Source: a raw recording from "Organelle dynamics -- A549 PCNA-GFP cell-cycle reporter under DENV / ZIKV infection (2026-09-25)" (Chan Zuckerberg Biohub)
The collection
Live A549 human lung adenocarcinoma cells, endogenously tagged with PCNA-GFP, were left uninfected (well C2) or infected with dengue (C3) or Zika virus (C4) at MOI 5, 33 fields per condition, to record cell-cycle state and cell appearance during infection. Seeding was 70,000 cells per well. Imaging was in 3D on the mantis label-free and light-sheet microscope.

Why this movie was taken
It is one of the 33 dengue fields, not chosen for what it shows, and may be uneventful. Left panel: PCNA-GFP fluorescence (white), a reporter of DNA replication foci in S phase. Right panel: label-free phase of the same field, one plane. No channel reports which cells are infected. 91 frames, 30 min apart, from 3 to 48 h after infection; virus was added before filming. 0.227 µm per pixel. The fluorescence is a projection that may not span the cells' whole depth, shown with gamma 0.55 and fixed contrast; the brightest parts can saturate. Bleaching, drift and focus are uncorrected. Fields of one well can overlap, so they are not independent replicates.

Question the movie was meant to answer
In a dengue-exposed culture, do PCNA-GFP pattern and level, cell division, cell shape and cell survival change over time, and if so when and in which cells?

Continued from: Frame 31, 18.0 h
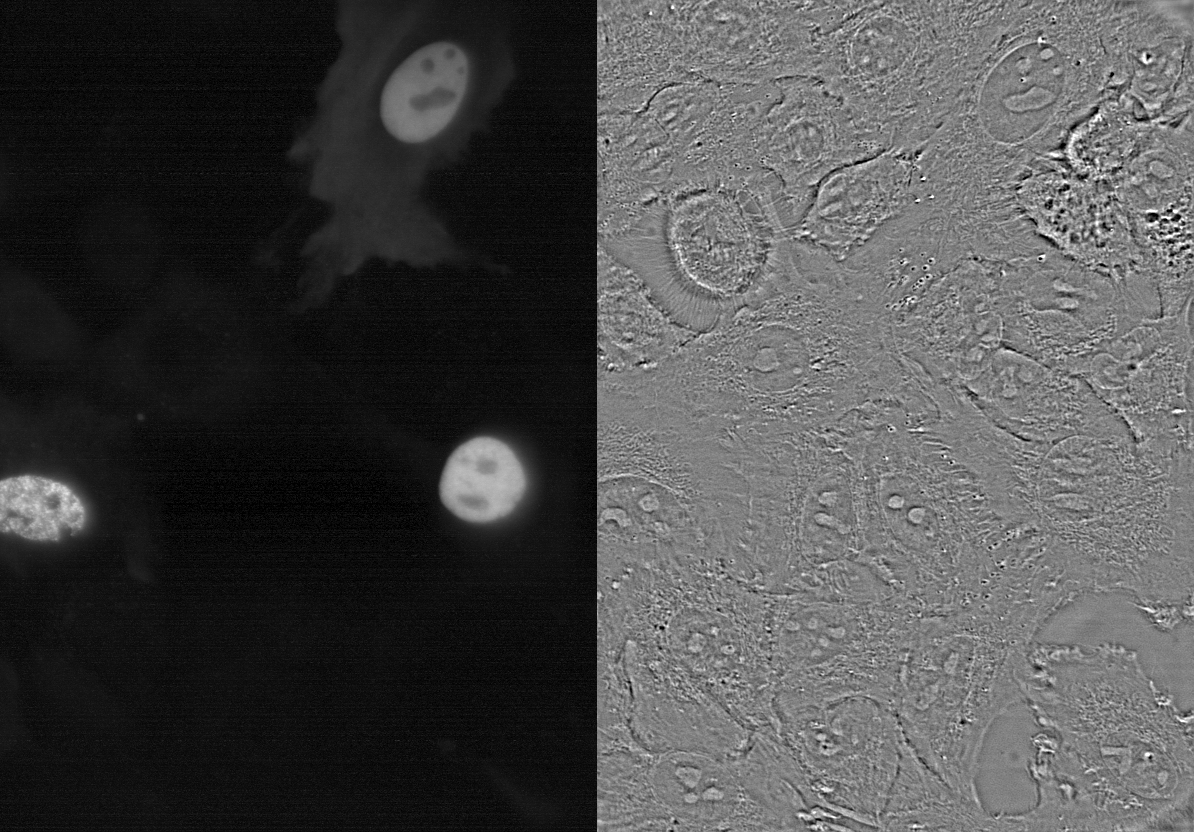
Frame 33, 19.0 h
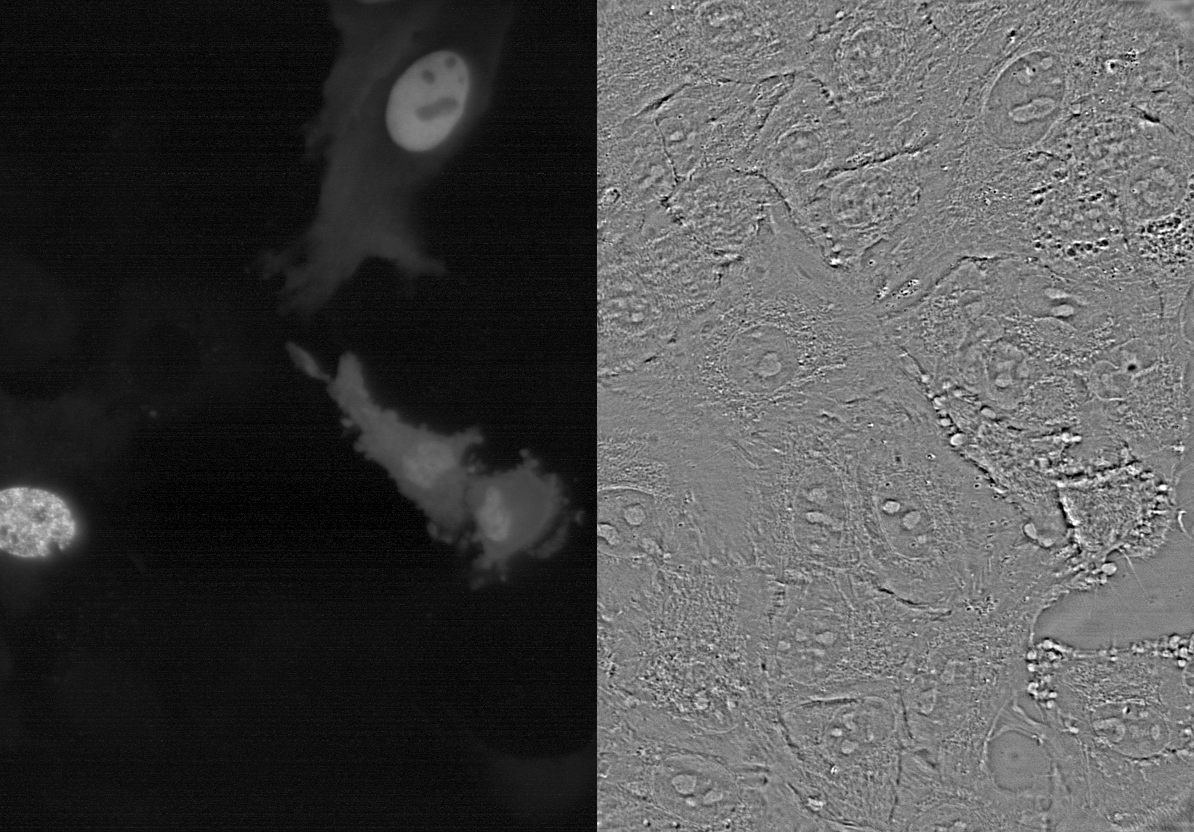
The long-replicating cell divides, completing S, G2 and M in this dengue-exposed culture. Its nuclear envelope breaks down between 18 and 18.5 h: the cell rounds and its PCNA goes from a bright nucleus with nucleolar voids to a dimmer, even cytoplasmic pool. A faint dark band across that pool is probably the metaphase plate excluding PCNA. By 19 h two blebbing daughters lie on either side of the band's former plane, each with a brighter centre as nuclei re-form and re-import PCNA. One daughter spreads along the line of a retraction fibre, probably reusing adhesions left by its mother. G2 therefore lasted only about 1.5 to 2.5 h, giving no sign of a G2 arrest, although this cell's infection status is unknown.

The other rounded cell cleaves by 18.5 h and flattens by 19 h. The vesicle-rich masses also flatten, which favours division, but clear paired nuclei are not resolved. The left cell stays in S phase and the upper nucleus stays diffuse.

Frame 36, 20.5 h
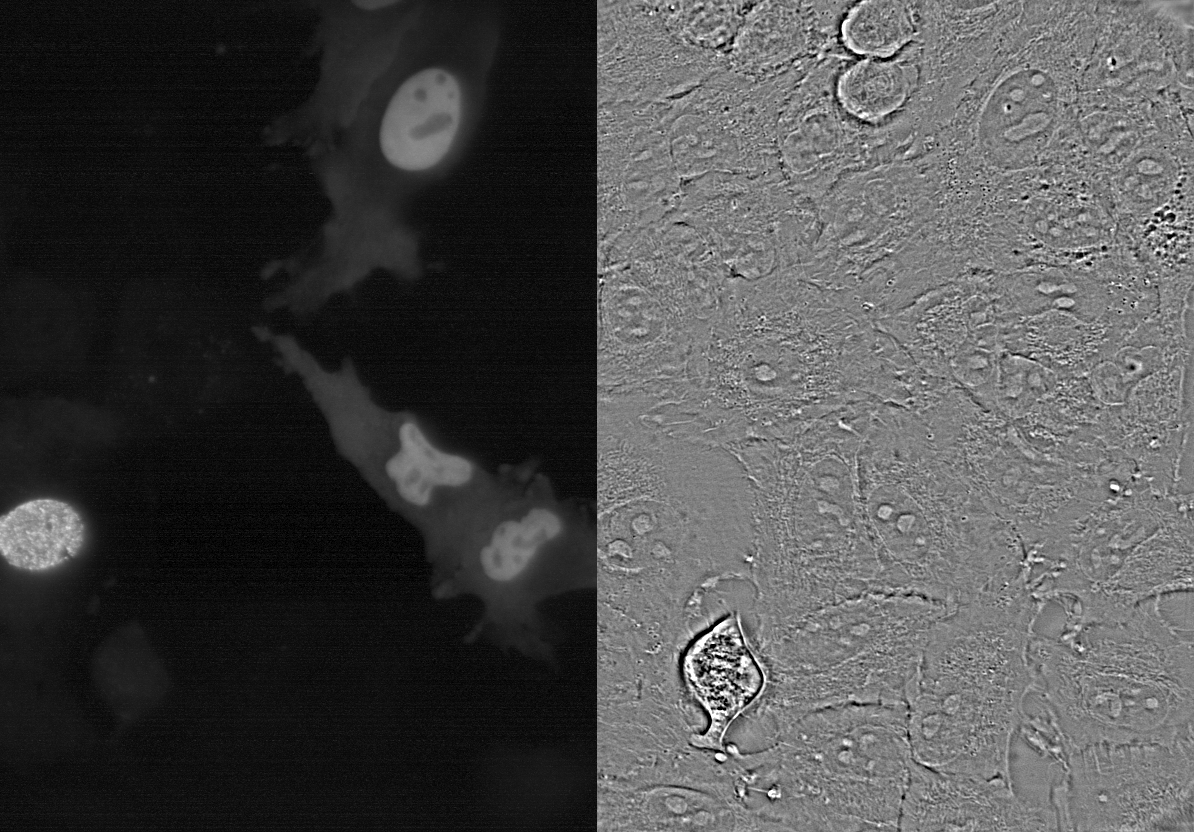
A cell below the left replicating cell shows the first clear sign of death. Flat and granular at 19 h, it pulls off its neighbours into a mass of blebs on retraction fibres by 19.5 h, then shrinks into one dense, irregular body by 20.5 h without separating into respreading daughters. This suggests apoptosis, though no caspase or membrane marker confirms it. Faint fluorescence appears in the shrunken body, perhaps concentrated low-level PCNA-GFP or autofluorescence. Dengue could be responsible, but so could ordinary turnover.

Division continues. Two upper cells cleave, one by 20 h with daughters flattening, the other by 20.5 h and still round. Nuclei emerging where the vesicle-rich masses lay strengthen the case that they divided.

The PCNA-positive daughters re-import the clamp into sharp, diffuse nuclei with nucleoli, consistent with early G1. Their lobed outlines probably reflect uneven reassembly or cytoskeletal load during spreading. The left cell stays in S phase with finer, denser speckle; the upper nucleus remains diffuse.

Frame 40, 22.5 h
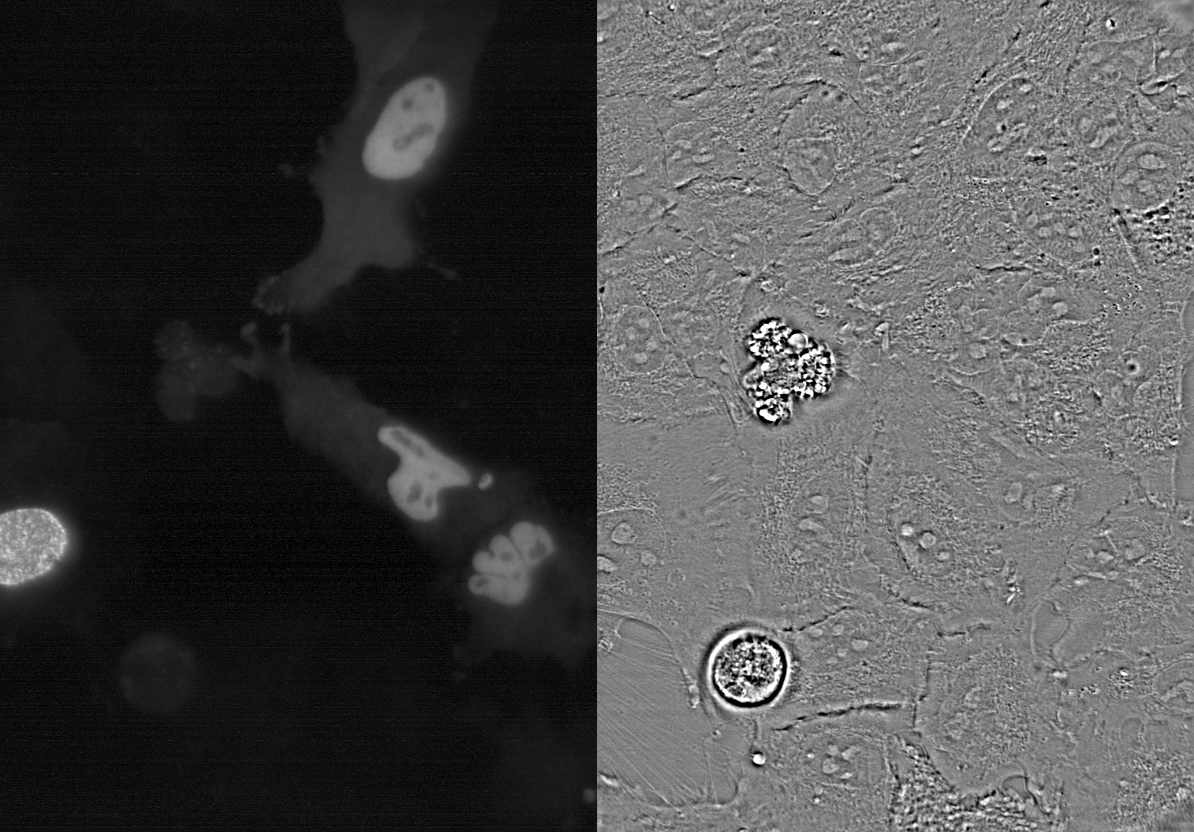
A second cell is dying, above the first, and it dismantles within 1.5 h. Flat with a readable nucleus at 21 h, it retracts amid peripheral blebs by 21.5 h, collapses into a granular mass by 22 h and separates into dense lobes by 22.5 h. This sequence strongly resembles apoptosis, probably driven by caspase-activated actomyosin contraction. The earlier dying cell instead rounds into a dense sphere by 21 h and never respreads. Both gain faint fluorescence as they condense, so thickness or autofluorescence may explain it. Two deaths in about three hours could reflect dengue, but infection remains unmarked.

Other cells still cycle: the upper daughters flatten, and a lower cell rounds at 21.5 h, then blebs and flattens by 22.5 h, probably after division.

The PCNA-positive daughters stay diffuse, but their nuclei become more deeply lobed. A small PCNA-positive body beside one suggests a micronucleus or pinched lobe. The left nucleus gains brighter foci among its speckle, consistent with mid S phase.

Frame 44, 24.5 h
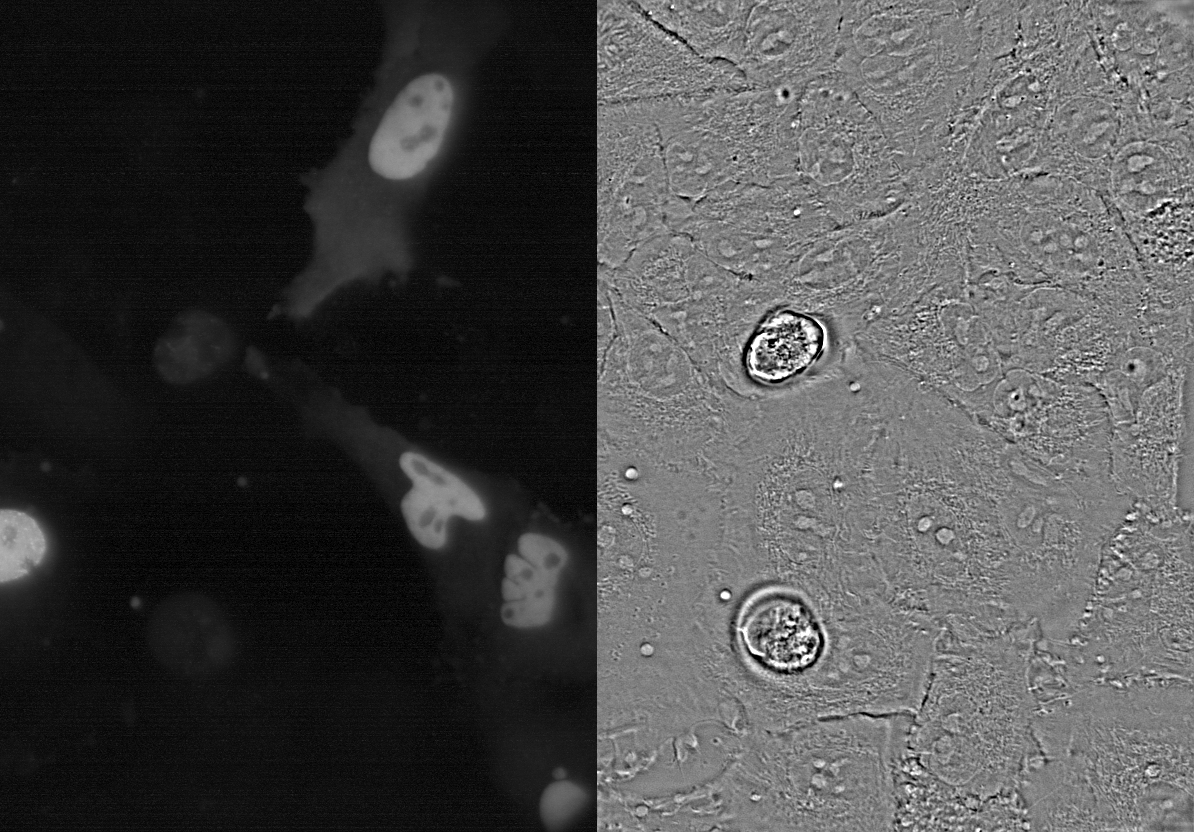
The left cell loses its replication foci within an hour, about 11 h after entering S phase. At 23 h its PCNA is still a dense speckle with a beaded rim; by 24 h it is almost smooth, the nucleoli show again and only a few small spots remain. The first replicating cell passed through large late foci before this point, and the visible part of this nucleus never does. Clamps may have been released because late S was brief or lay in the part beyond the field edge, or because replication stopped before it was complete; low-dose hydroxyurea also removes mid and late patterns in other cells [PMC3447815].

The second dying cell passes from active apoptotic blebbing into a quieter stage. Its granular lobes round up by 23 h, then a smooth oval body with a few broad blisters replaces them. Probably contraction has run down and the membrane is losing support, as in secondary necrosis. The earlier dead cell stays spherical; neither respreads.

The PCNA-positive daughters remain diffuse and lobed, consistent with G1. The right one starts to bleb along one margin at 24 to 24.5 h although her nucleus still holds its PCNA. The small body beside her sister is no longer separate from 23 h, which favours a nuclear lobe over a micronucleus. Another diffuse PCNA-positive nucleus enters at the lower right; I see no clear new division.

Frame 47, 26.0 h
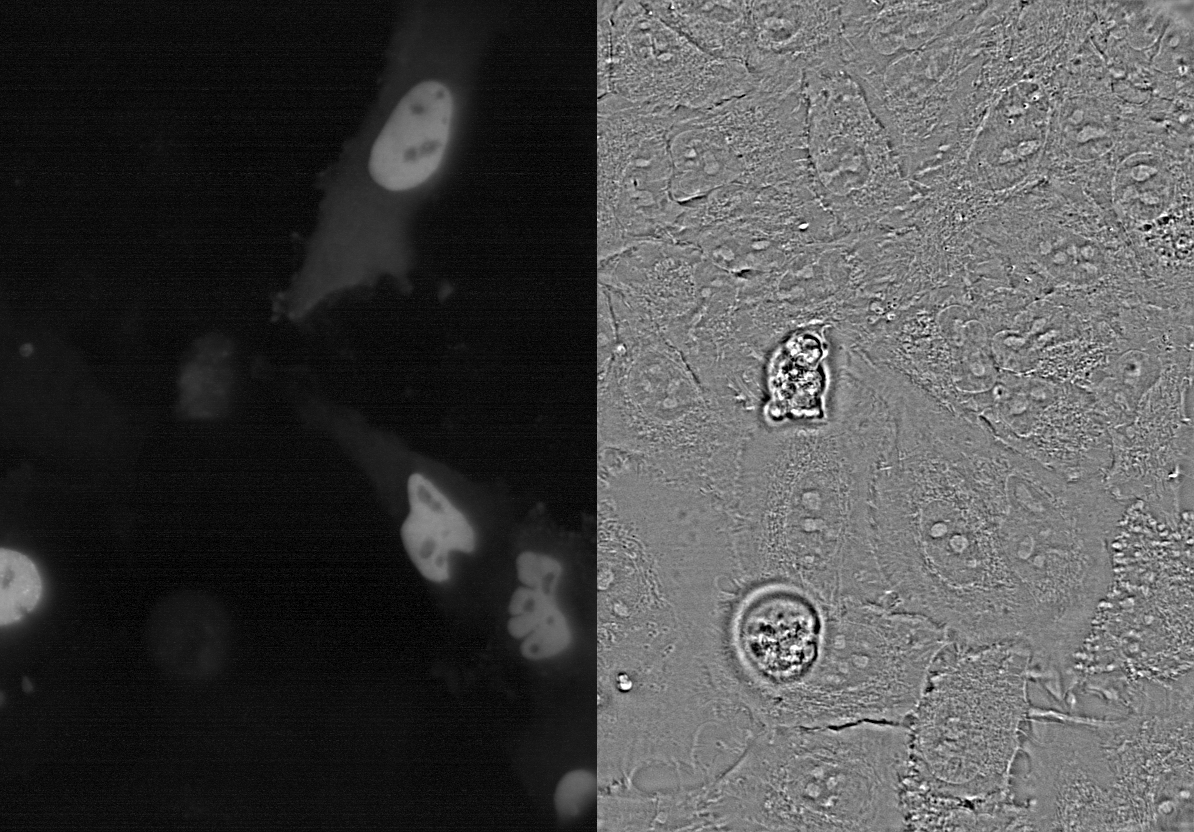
The right PCNA-positive daughter is under stress before any nuclear change: the blebs that began along one margin cover most of her surface by 26 h, while her lobed nucleus keeps its PCNA and she stays attached. Her sister beside her stays flat, so the blebbing is confined to one of the pair. Cortical contraction detached from the membrane probably drives it; alone it does not prove death.

The second dying cell continues to break down. Its smooth oval body becomes lobed at 25 h, then shrinks into a narrow, angular mass with small blisters by 26 h, probably as residual contraction or volume loss crumples the corpse. The first dead cell remains a sphere.

The left PCNA-positive nucleus stays nearly smooth, with a few small spots and a visible nucleolus, so the loss of foci at 24 h was lasting. The upper nucleus has stayed diffuse since 3 h. That far exceeds the roughly 2 h G2 seen earlier, favouring prolonged G1 or quiescence, although G2 arrest remains possible.

The daughters' nuclei remain diffuse, as in G1, and the left one's tail tip fades as it probably retracts. Near the lower gap, a cell narrows and a taut strand remains beside it, consistent with contraction against its attachments.

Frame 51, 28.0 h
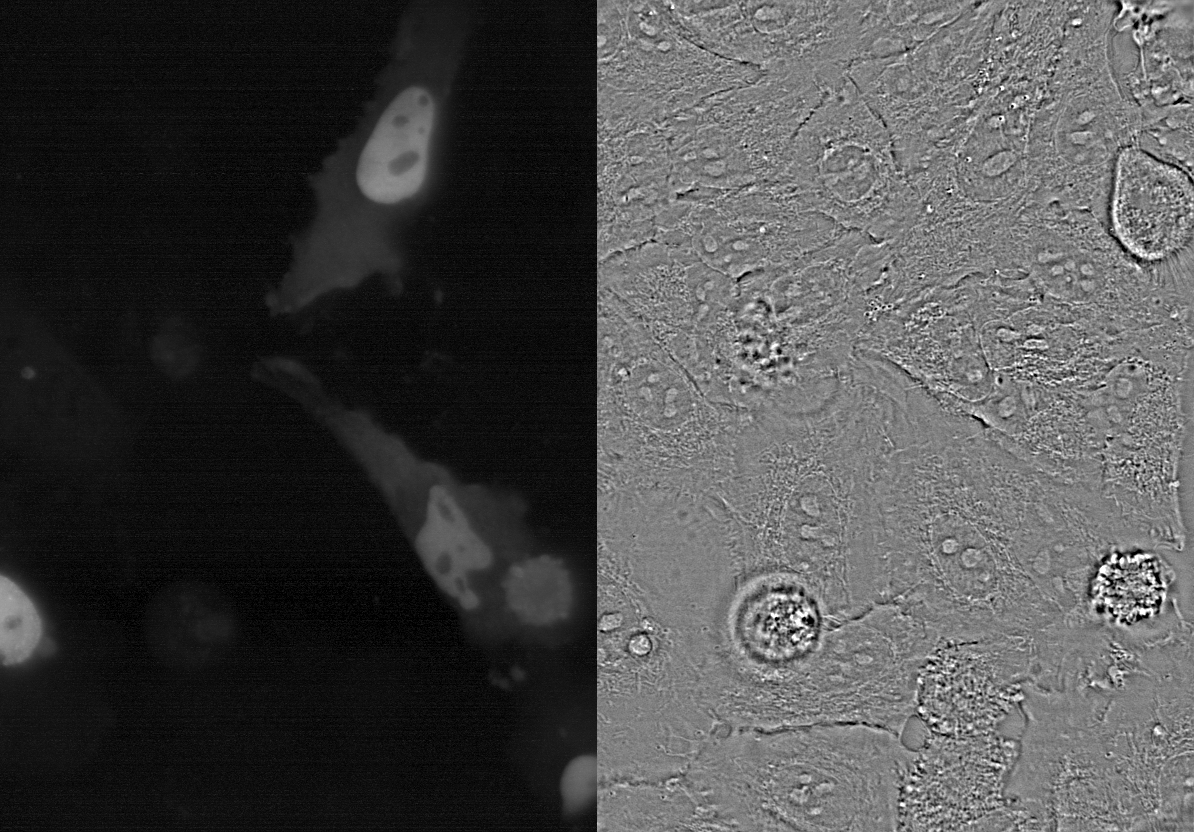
One PCNA-positive daughter dies about 8 h after her mother's division, and at the same time her sister's nuclear envelope apparently ruptures. Both nuclei are bright at 26.5 h. By 27 h the blebbing right daughter is a contracted mass without a distinct nucleus, condensing further by 27.5 h, as in apoptosis. In the left daughter the nuclear signal falls to less than half and the cytoplasm brightens, so her nucleus-to-cytoplasm ratio drops from about 9 to 2 within 30 min. She stays spread, and the ratio climbs back to about 3.5 by 28 h. An abrupt loss followed by re-accumulation is how interphase rupture and resealing appear with other nuclear reporters [PMC8657813], and it argues against caspase damage to the pores. Her deeply lobed nucleus is probably fragile, and the pull of her contracting sister could have been the trigger; shared infection or inherited damage remain possible.

The narrowed cell at the lower gap was entering mitosis: it rounds at 26.5 h, divides by 27 h and its daughters respread. Another cell rounds at the right edge by 28 h. A blebbing body at the upper right edge from 26.5 h may be another death. The second corpse blurs, probably lifting off. The left nucleus stays nearly smooth with a few small spots.

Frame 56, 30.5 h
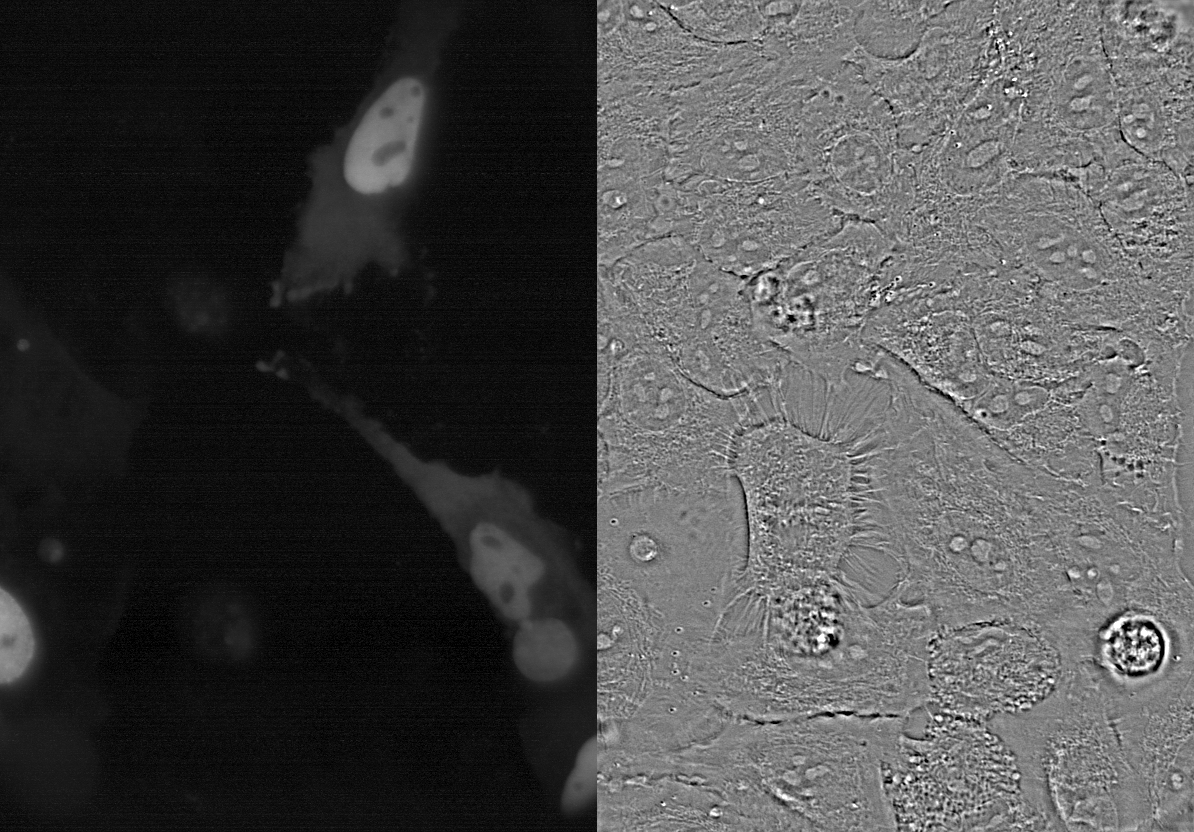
The surviving PCNA-positive daughter reseals her nucleus and then loses containment a second time. Her nuclear PCNA keeps recovering to about five times the cytoplasmic level at 29 h, then falls abruptly to about 2.5 times at 29.5 h while the cytoplasm brightens again, and begins to recover to 3 by 30.5 h. Repeated rupture and repair of a weak envelope explains this better than a steady leak; altered transport is a less likely alternative. Small bulges at the end of her nucleus at 28.5 to 29 h may be where the envelope is weakest. She stays spread while her tail thins. Her dead sister's blebs merge into a smooth sphere by 30 h, as in the first corpse, probably because cortical contraction has run down.

Mitosis also continues. A central cell without detectable PCNA-GFP loses visible nucleoli by 30 h, then retracts onto dense radial fibres by 30.5 h, probably rounding for division. The cell rounded at the right edge flattens by 28.5 h, and a border later separates two nuclei, suggesting it divided. The blebbing body at the upper right edge never respreads, so it was probably another death.

A neighbour below fills with foamy vacuoles at 28.5 to 30 h that lessen by 30.5 h, so this state is reversible and not clearly dengue damage. The left nucleus looks smooth; the upper stays diffuse.

